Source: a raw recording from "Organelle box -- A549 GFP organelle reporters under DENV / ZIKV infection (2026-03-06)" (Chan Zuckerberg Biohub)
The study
Live A549 human lung adenocarcinoma cells, each well carrying one GFP-tagged organelle marker, are imaged in 3D every 6 h on a spinning-disk confocal: two uninfected wells, one given Dengue virus, one given Zika virus.

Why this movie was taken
It is one of 9 fields from the Dengue well (C1) with the MAP4 marker, part of a survey of organelles under infection; it was not chosen for what it shows. Left panel: GFP-tagged MAP4, marking microtubules, as the archive's maximum projection, which may not span the whole cell depth; gamma 0.7, brightest parts can saturate. Right panel: label-free phase of the same field, one plane, reconstructed from brightfield. Scale 0.353 µm per pixel. Four frames, at 0, 6, 12 and 18 h after the first; filming began a few hours after virus was added, exact delay and dose not given. No channel reports which cells are infected. Cells can move, divide or detach unseen between frames. Bleaching, drift and focus are uncorrected. Fields of one well may overlap and are not independent replicates.

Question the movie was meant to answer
Do microtubule organisation, cell shape or cell number change over 18 h in a Dengue-exposed well, and does any change differ from uninfected wells?

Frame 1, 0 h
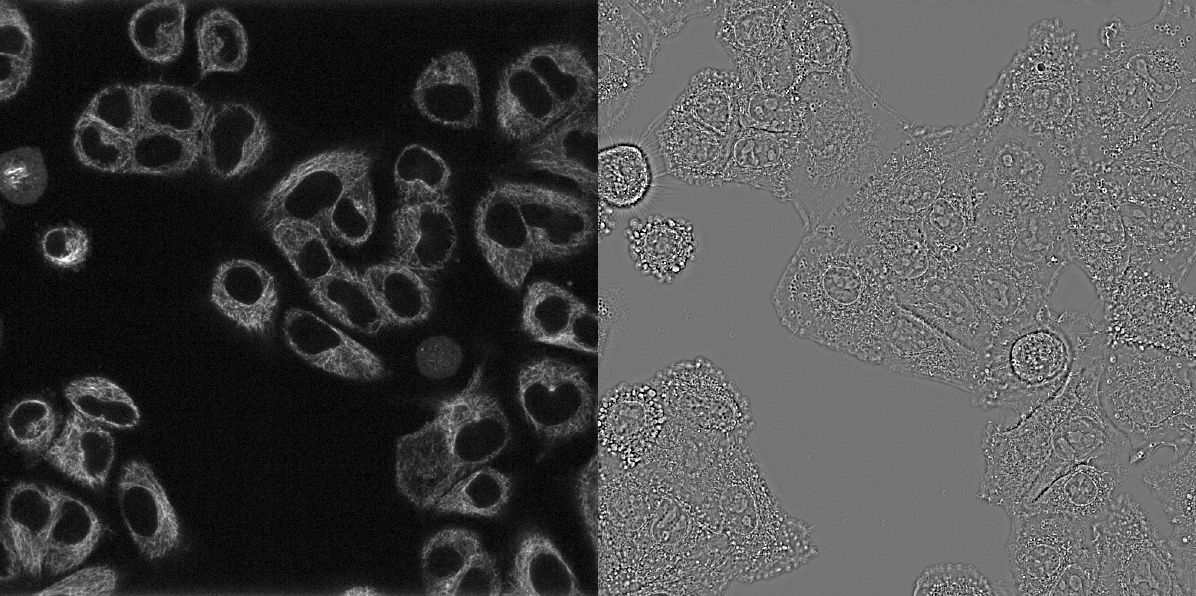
These A549 cells form flat epithelial islands, and their microtubules carry vesicles, position organelles and, at division, rebuild into the spindle. MAP4 binds along microtubules and stabilises them, so the tagged protein traces the network and leaves nuclei as dark voids. Dengue enters by endocytosis and replicates on ER membranes. In other work, flaviviruses, Zika most clearly, gather microtubules around perinuclear replication sites. The experiment asks whether such remodelling, rounding or cell loss follows here.

Most cells are in interphase: fine filaments ring each nucleus and fan into the cytoplasm, often more densely on one side. That asymmetry is ordinary in A549 and is not evidence of infection. Phase shows thin, joined cell margins where MAP4 appears absent, so the projection probably misses the basal lamellae and the dark gaps between networks are not true gaps.

Three cells have rounded up. The one at the left edge holds a bright, spindle-like array in a hazy cytoplasm, so it is probably in mitosis. Another, beside the central island, has only diffuse MAP4: it could be mitotic with its spindle out of range, or dying. The third, small and knobbly in phase, has a bright collapsed network around its nucleus and may be blebbing or respreading. Open substrate remains for growth, and infection status is unknown.

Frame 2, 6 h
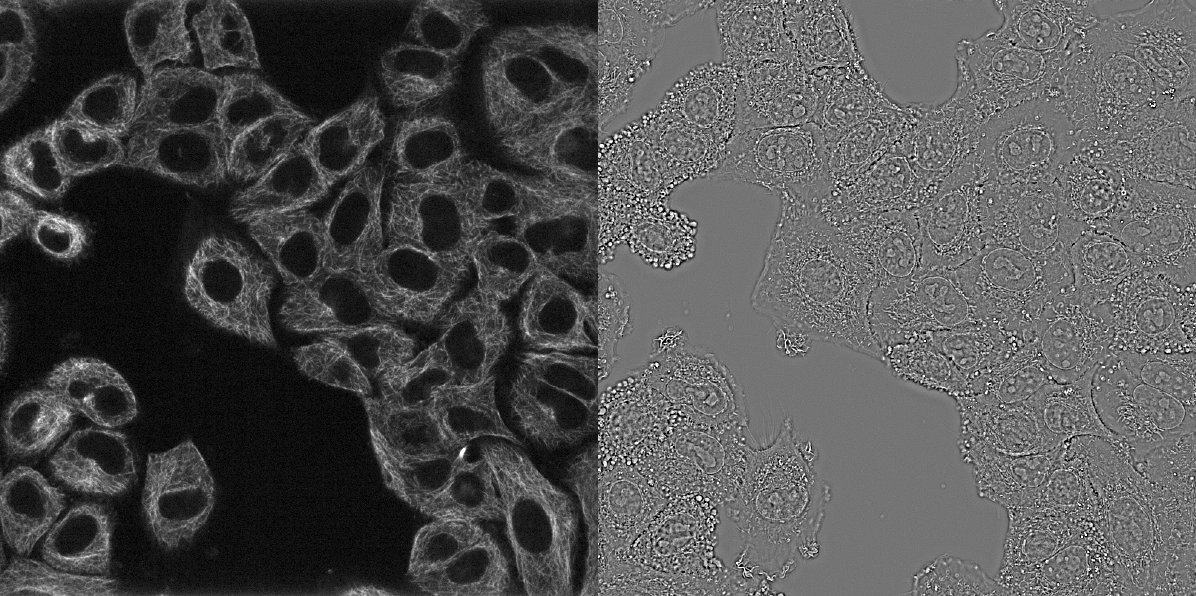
The cells keep spreading and packing together, with no general microtubule collapse around nuclei; open substrate in phase falls from about 31% to 22% of the field. MAP4 filaments now reach nearer the cell margins, and networks fill much of the central island that looked empty before. Phase already showed cells there, and four uninfected fields make the same jump between 0 and 6 h, so this gain is not a Dengue effect; it is probably mostly a lower projection plane rather than new microtubule growth. Migration and division may also have added cells, but the MAP4 view cannot give a reliable count.

Both smooth, rounded cells are gone. Flat interphase cells lie where each had been, which favours completed mitosis, although unseen detachment remains possible. A short, intense MAP4 bar between two lower-island cells is probably a midbody, the microtubule bundle left in the bridge between daughters. The knobbly cell still has its bright perinuclear network, so quick respreading after mitosis looks less likely.

In the lower-left island, an edge cell now stands partly apart with ragged protrusions, probably remodelling its contacts. None of this identifies infection.

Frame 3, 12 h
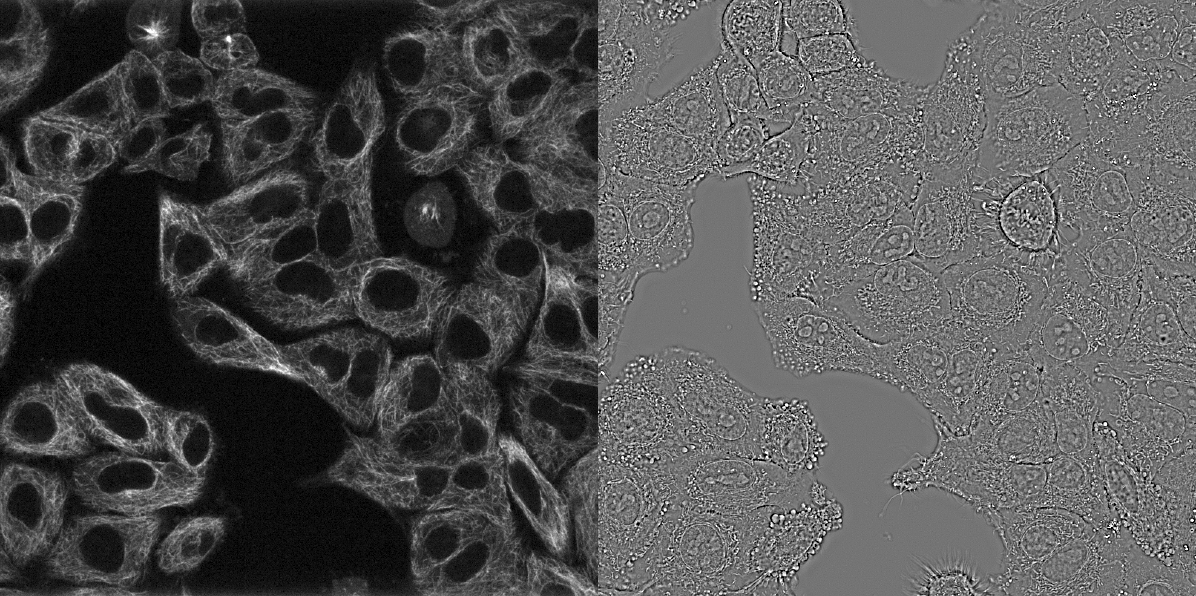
The population is still cycling, so Dengue exposure has not stopped division here. The central island holds a newly rounded cell whose MAP4 has left the interphase network for a spindle-like array in hazy cytoplasm, while phase shows retraction fibres anchoring it to its old footprint. A cell at the top edge has a bright, radiating spindle or aster. Beside it, a bright spot between two compact cells is probably a midbody. A spiky rounded cell at the bottom edge has only diffuse MAP4 and is probably mitotic too. In the upper-left island, two small cells separated by clefts lie where one large interphase cell lay at 6 h, so they are probably daughters still respreading. The earlier midbody is no longer seen, consistent with abscission. Uninfected fields also show spindles and midbodies during these hours.

Interphase networks remain extended, without general perinuclear collapse. Edge cells of the central island have elongated, with microtubules aligned along their long axes or free margins, probably reflecting spreading and tension. Cells at the lower-left island's edge have rearranged, and the ragged cell no longer stands apart.

Flat cells occupy the knobbly cell's former site; it may have respread, moved or detached, so its earlier blebbing cannot be read as death. A modest or patchy infection effect remains possible.

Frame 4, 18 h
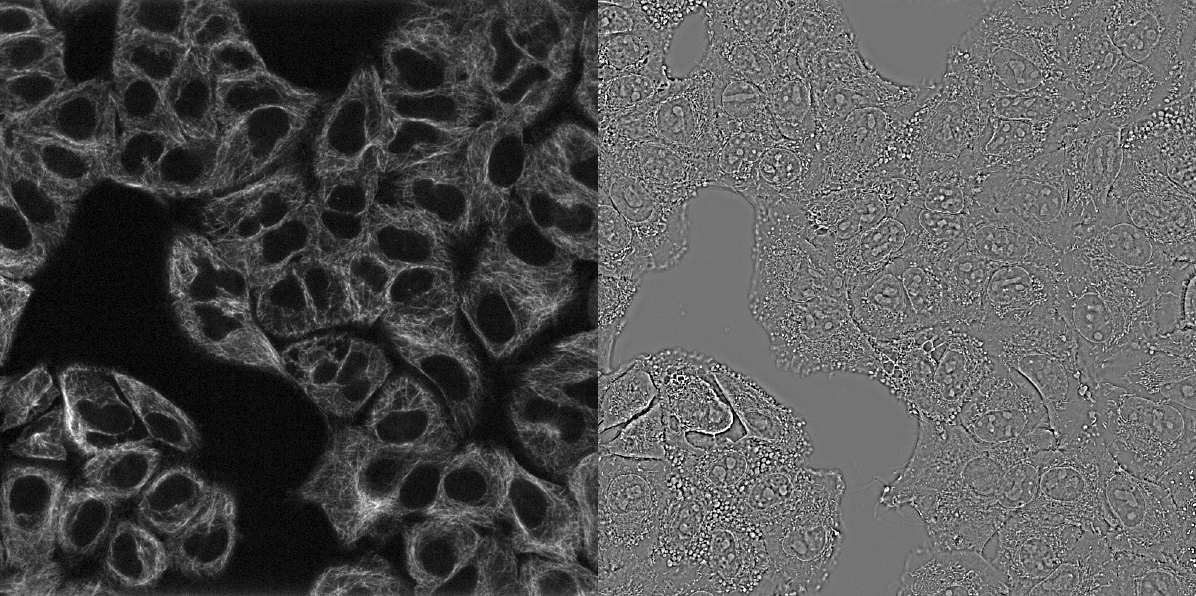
The 12 h mitotic cells have probably finished dividing. Flat interphase cells with extended MAP4 networks occupy the sites of the central and top-edge rounded cells, and the spiky cell at the bottom edge has apparently respread. A newly rounded cell with diffuse MAP4 is cut by the right edge, so rounding continues although no clear spindle is in view.

Some central-island cells and one lower-left cell now contain clustered round inclusions in phase, the largest about 3 µm across. In one beside the open substrate, microtubules skirt matching voids, so these are probably vacuoles or swollen endosomes. A cell in a second Dengue field is packed with similar ones at 18 h but not at 12 h; four uninfected fields show only smaller inclusions. Zika causes vacuolation in other work (PMC7508361), but stress or macropinocytosis could also do this.

Two neighbouring edge cells have notched or lobed MAP4 voids with microtubules in the notches. Phase does not resolve matching nuclear outlines, and uninfected cells also have notched voids.

In the lower-left island, several cells have become angular, with bright peripheral bundles and sharp clefts. Two small ones, each with microtubules radiating from a bright focus, stand where one large cell stood at 12 h, so they are probably fresh daughters. Uninfected cells show similar clefts around dividing cells; contraction could also contribute.

There is no general microtubule collapse or obvious mass cell loss.

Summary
A549 cells use microtubules to hold their shape, carry vesicles and separate chromosomes. MAP4 binds and stabilises these polymers, so its tag reports the network but does not report infection. At 0 h, most cells had interphase networks around their nuclei, and one rounded cell was probably in mitosis. By 6 h, cells had spread and packed more closely. MAP4 reached nearer their margins, but uninfected fields made the same jump, so a lower projection plane probably explains most of it. A short, intense bar suggested a midbody. At 12 h, a central cell had a spindle-like array, a top-edge cell a bright aster or spindle, and a small pair had replaced one large cell, so the population was still cycling. By 18 h, flat cells occupied both mitotic sites, consistent with completed division, and another rounded cell lay at the right edge. Open substrate had fallen from about 31% to 12% of the field. Some cells now held vacuole-like inclusions, and several lower-left cells had become angular with sharp clefts between them. Interphase networks stayed extended overall.

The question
Microtubule organisation and cell shape change locally, through mitosis, edge elongation, vacuoles and angular cells, but no frame shows general perinuclear collapse. Cell number probably rises: division-like figures accompany narrowing substrate, and a rough count of nuclear voids goes from about 48 at 6 h to 63 at 18 h. Migration, unseen detachment and the incomplete projection prevent a reliable count.

Compared with four uninfected fields from two wells, no clear difference appears. They also divide, fill substrate (49–61% open falling to 17–40%), gain nuclear voids from 6 to 18 h, and at 18 h weight MAP4 toward the nucleus as much as here (near-to-far ratio 1.15–1.64, against 1.16). Conspicuous vacuoles at 18 h are the one candidate difference, in a few cells of two Dengue fields. One Dengue well, no infection label and unmatched starting density mean a modest or patchy effect cannot be excluded. The time may also be short: in other work Zika replication compartments rise steeply only from about 16 h after infection (PMC10754076), and Zika's microtubule cages were shown at 24 h in liver cells (PMC10766649).

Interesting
1. At 18 h, clustered round inclusions, with microtubules skirting voids in one cell, could be swollen endosomes, macropinosomes or dilated ER. A second Dengue field has a cell packed with them, while uninfected fields show only smaller ones. I am fairly confident they are vacuoles, but not of their origin, and too few cells are affected to blame Dengue. Dextran uptake, LAMP1 and ER markers with Dengue NS3 or envelope staining could separate these.

2. At 18 h, two edge cells have notched or lobed MAP4 voids with filaments in the notches. Microtubules may press on a soft nucleus, or the cells may be multilobed or multinucleate after faulty division. Confidence is moderate for the void's shape and low for the nucleus and cause, since phase does not resolve the outline. A heart-shaped void at 0 h and notched voids in uninfected cells suggest this is ordinary. A DNA and lamin label, frequent imaging and brief nocodazole would test this.

3. At 18 h, several lower-left cells are angular, with bright peripheral bundles and sharp clefts. Two small ones with radiating microtubules replace one larger cell, and uninfected cells show similar clefts around dividing cells, so recent division probably explains part of this; contraction or weakened junctions may add to it. Frequent imaging, E-cadherin and phospho-myosin staining, and ROCK inhibition could test it.

